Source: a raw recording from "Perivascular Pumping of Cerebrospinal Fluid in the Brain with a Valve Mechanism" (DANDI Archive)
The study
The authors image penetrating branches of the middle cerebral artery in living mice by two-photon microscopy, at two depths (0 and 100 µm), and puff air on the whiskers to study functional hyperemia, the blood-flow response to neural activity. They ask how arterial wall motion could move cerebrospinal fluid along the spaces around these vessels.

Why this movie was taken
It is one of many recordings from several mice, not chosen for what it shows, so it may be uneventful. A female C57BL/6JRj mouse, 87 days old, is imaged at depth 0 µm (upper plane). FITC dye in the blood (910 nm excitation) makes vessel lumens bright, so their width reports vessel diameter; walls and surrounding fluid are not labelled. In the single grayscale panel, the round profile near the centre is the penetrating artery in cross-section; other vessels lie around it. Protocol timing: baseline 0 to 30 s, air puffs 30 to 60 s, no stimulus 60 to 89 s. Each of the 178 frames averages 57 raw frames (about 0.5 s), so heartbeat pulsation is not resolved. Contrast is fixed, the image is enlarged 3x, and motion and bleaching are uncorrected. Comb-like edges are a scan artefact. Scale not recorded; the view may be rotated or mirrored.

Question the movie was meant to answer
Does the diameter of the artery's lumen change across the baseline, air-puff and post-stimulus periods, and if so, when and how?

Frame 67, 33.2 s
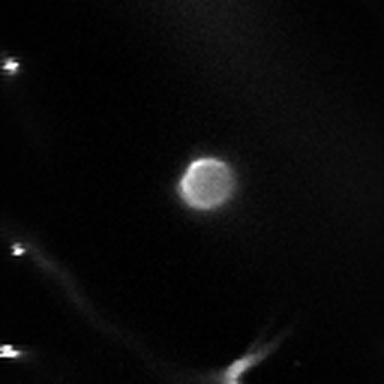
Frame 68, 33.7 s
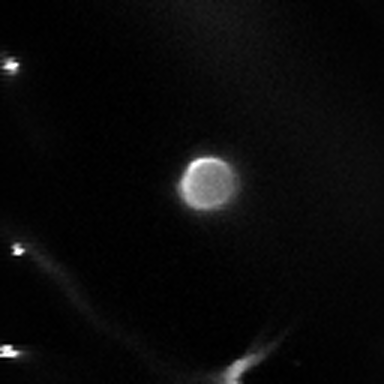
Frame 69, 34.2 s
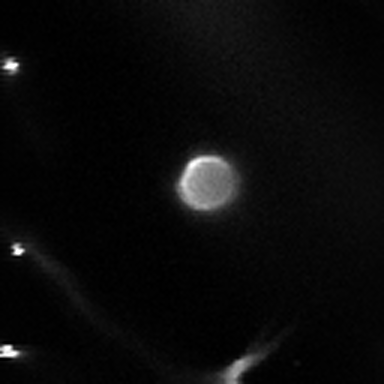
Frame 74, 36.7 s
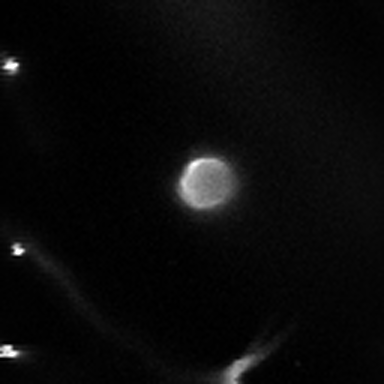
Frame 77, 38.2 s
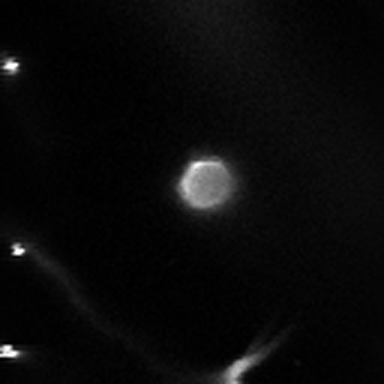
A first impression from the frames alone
The artery answers a 30 s puff period with three separate dilations instead of one plateau. The lumen widens by 12 to 14% three times, peaking near 35, 46 and 56 s, and falls back between peaks while the puffs should still be running. Work cited in the notes describes an early peak followed by further widening during 30 s of puffs in awake mice, so a repeated response is unexpected. Entrained or amplified vasomotion, repeated arousal, or puffs delivered in bursts could each pace it. For perivascular fluid, three strokes would mean a pumping pattern rather than a single squeeze. The notes say the later peaks are at different times in other recordings, so a fixed rhythm is not established.

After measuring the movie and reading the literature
Brain artery pulses repeatedly during whisker puffs
In three of three recordings from one mouse, a brain artery widened in three separate bursts at irregular times during or just after half a minute of whisker puffs, while a second mouse's artery widened once and a third's hardly changed.

What is untested comes first. There is no puff log, whisking, pupil or locomotion record, and the record does not say whether the mice were awake. The cause of the repeated dilations therefore cannot be settled here.

The dilations themselves are real. In the main movie diameter rises 12.3% at 34.7 s, 12.2% near 46 s and 10.7% near 56 s, falling to baseline after the first peak but only to +2.5% after the second. Frame noise is 0.4%. A gradient-edge measure correlates at 0.98 and the field moves at most 0.3 pixel; fixed thresholds give the same three peaks, the third weaker at the highest; the lumen visibly rounds out at the peaks. Averaging 0.5 s of raw frames cannot make events lasting several seconds. Each event rises fast and decays over several seconds, unlike a sinusoid.

The pattern appears in 3 of 3 recordings of mouse 313, at two depths, in 0 of 2 of mouse 310, which dilates once, and in 0 of 1 of mouse 315, which has no clear response. It may be an individual trait or a session effect. The first onset is reproducible in five of five responding recordings, 31.5-32.9 s. The six later onsets are not, with intervals of 7.9-20.9 s.

Restriction of the later events to the puff period is suggestive only. Five of six start within nominal 30-60 s; one starts at 60.35 s. Circular shifts give a combined P of 0.012 for a window chosen afterwards, and about 0.05 from the two recordings that meet the nominal window. A rise at the start of the main recording is as prominent as its third puff event (7.6 against 7.4), though narrower in absolute width.

My preferred account, by inference and at about 45%, is an adapting onset response followed by re-activations through whisking, startle or arousal. Running at onset and offset of whisker stimulation is published (PMC9780254), and fidgeting and arousal are known haemodynamic drivers (PMC8802326). Against it, image motion preceded only two of six later onsets, and a strong motion burst in recording 2 brought little dilation. Irregular puff delivery is a serious rival because timing is nominal. Amplified vasomotion is weaker, given the unequal intervals.

The nearest opened paper, PMC9780254, shows an early peak with progressive later widening, in averages. I had suggested that averaging jittered peaks could produce that late phase; three trials averaged here remain bumpy, so this is not shown. The source paper could not be opened and may plot these traces. Several strokes per stimulus is a possible implication of the wall motion; no fluid was imaged.

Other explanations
1. Uneven or burst puff delivery (about 28%). For: sharp rises mostly within the puff period; the clock is nominal; first onset lags nominal start by about 2.4 s, so true timing may be offset, which would put the 60.35 s event inside the puffs. Against: one fixed burst schedule would align later events across trials and appear in mouse 310 (0 of 2). Irregular delivery is not excluded.
2. Stimulus-amplified or entrained vasomotion (about 22%). For: mean interval near 0.1 Hz; small baseline swings of several percent exist, and with gating only suggestive a spontaneous contribution to the later events remains open. Against: intervals 7.9-20.9 s, no held period, asymmetric shape, no ringing on after about 62 s.
3. Early-plus-late (bimodal) hyperaemia, late part broken up (about 4%). Against: return to within 0-2.5% of baseline in between (main).
4. Focus, drift or threshold artefact (about 1%). Against: area, edge and fixed-threshold measures agree, the field is still, and it repeats at two depths.

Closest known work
Nearest opened: PMC9780254: 30 s whisker puffs in awake mice; penetrating arterioles dilate within 5 s, then widen progressively; smooth-muscle calcium falls in two steps (about 2.5 s and 20-30 s); running at stimulus onset and offset. Same stimulus length and vessel type. Differs: averaged bimodal responses; separate dilations with return near baseline in single trials were not found in the passages read. What is left as new is that single-trial pattern, in one mouse.
PMC11023696 (opened): vasomotion locked, intermittently, to a 0.25 Hz visual stimulus after training. Differs: periodic stimulus.
PMC8802326 (opened): fidgeting and arousal drive much of spontaneous haemodynamic signal. It makes the behavioural account plausible, not shown here.
PMC9010417 (opened): locomotion before or during 2 s whisker stimulation alters the response; spontaneous walking coincides with large HbT rises. Shorter stimulus, no diameters.
PMC7441569 (opened): simulated functional hyperaemia and perivascular exchange; no repeated-dilation input in the passages read.
PMC12567072 (opened): valve model treats functional hyperaemia as about 0.1 Hz; no measured trace in the passages read.
Not available: PMC10509587, PMC10500159, PMC10987236, PMC3100929.

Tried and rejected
Drift as the source of the diameter change: shift at most 0.3 px. Threshold dependence: three peaks at all five fixed thresholds, third weaker at the highest. Image motion as a consistent trigger: 2 of 6 later onsets. Fixed 10 s rhythm: intervals 7.9-20.9 s. Fixed puff-burst schedule: later onsets disagree across trials and are missing in mouse 310. All-or-none amplitude: dropped. Independent-event P of 0.002: withdrawn for a circular-shift test. Averaging of jittered peaks into a smooth late phase: the mean of three trials is still bumpy (1.3-10.6%), so three trials do not show it. Source and companion papers not openly readable. All ten searches used; the eleventh was refused.

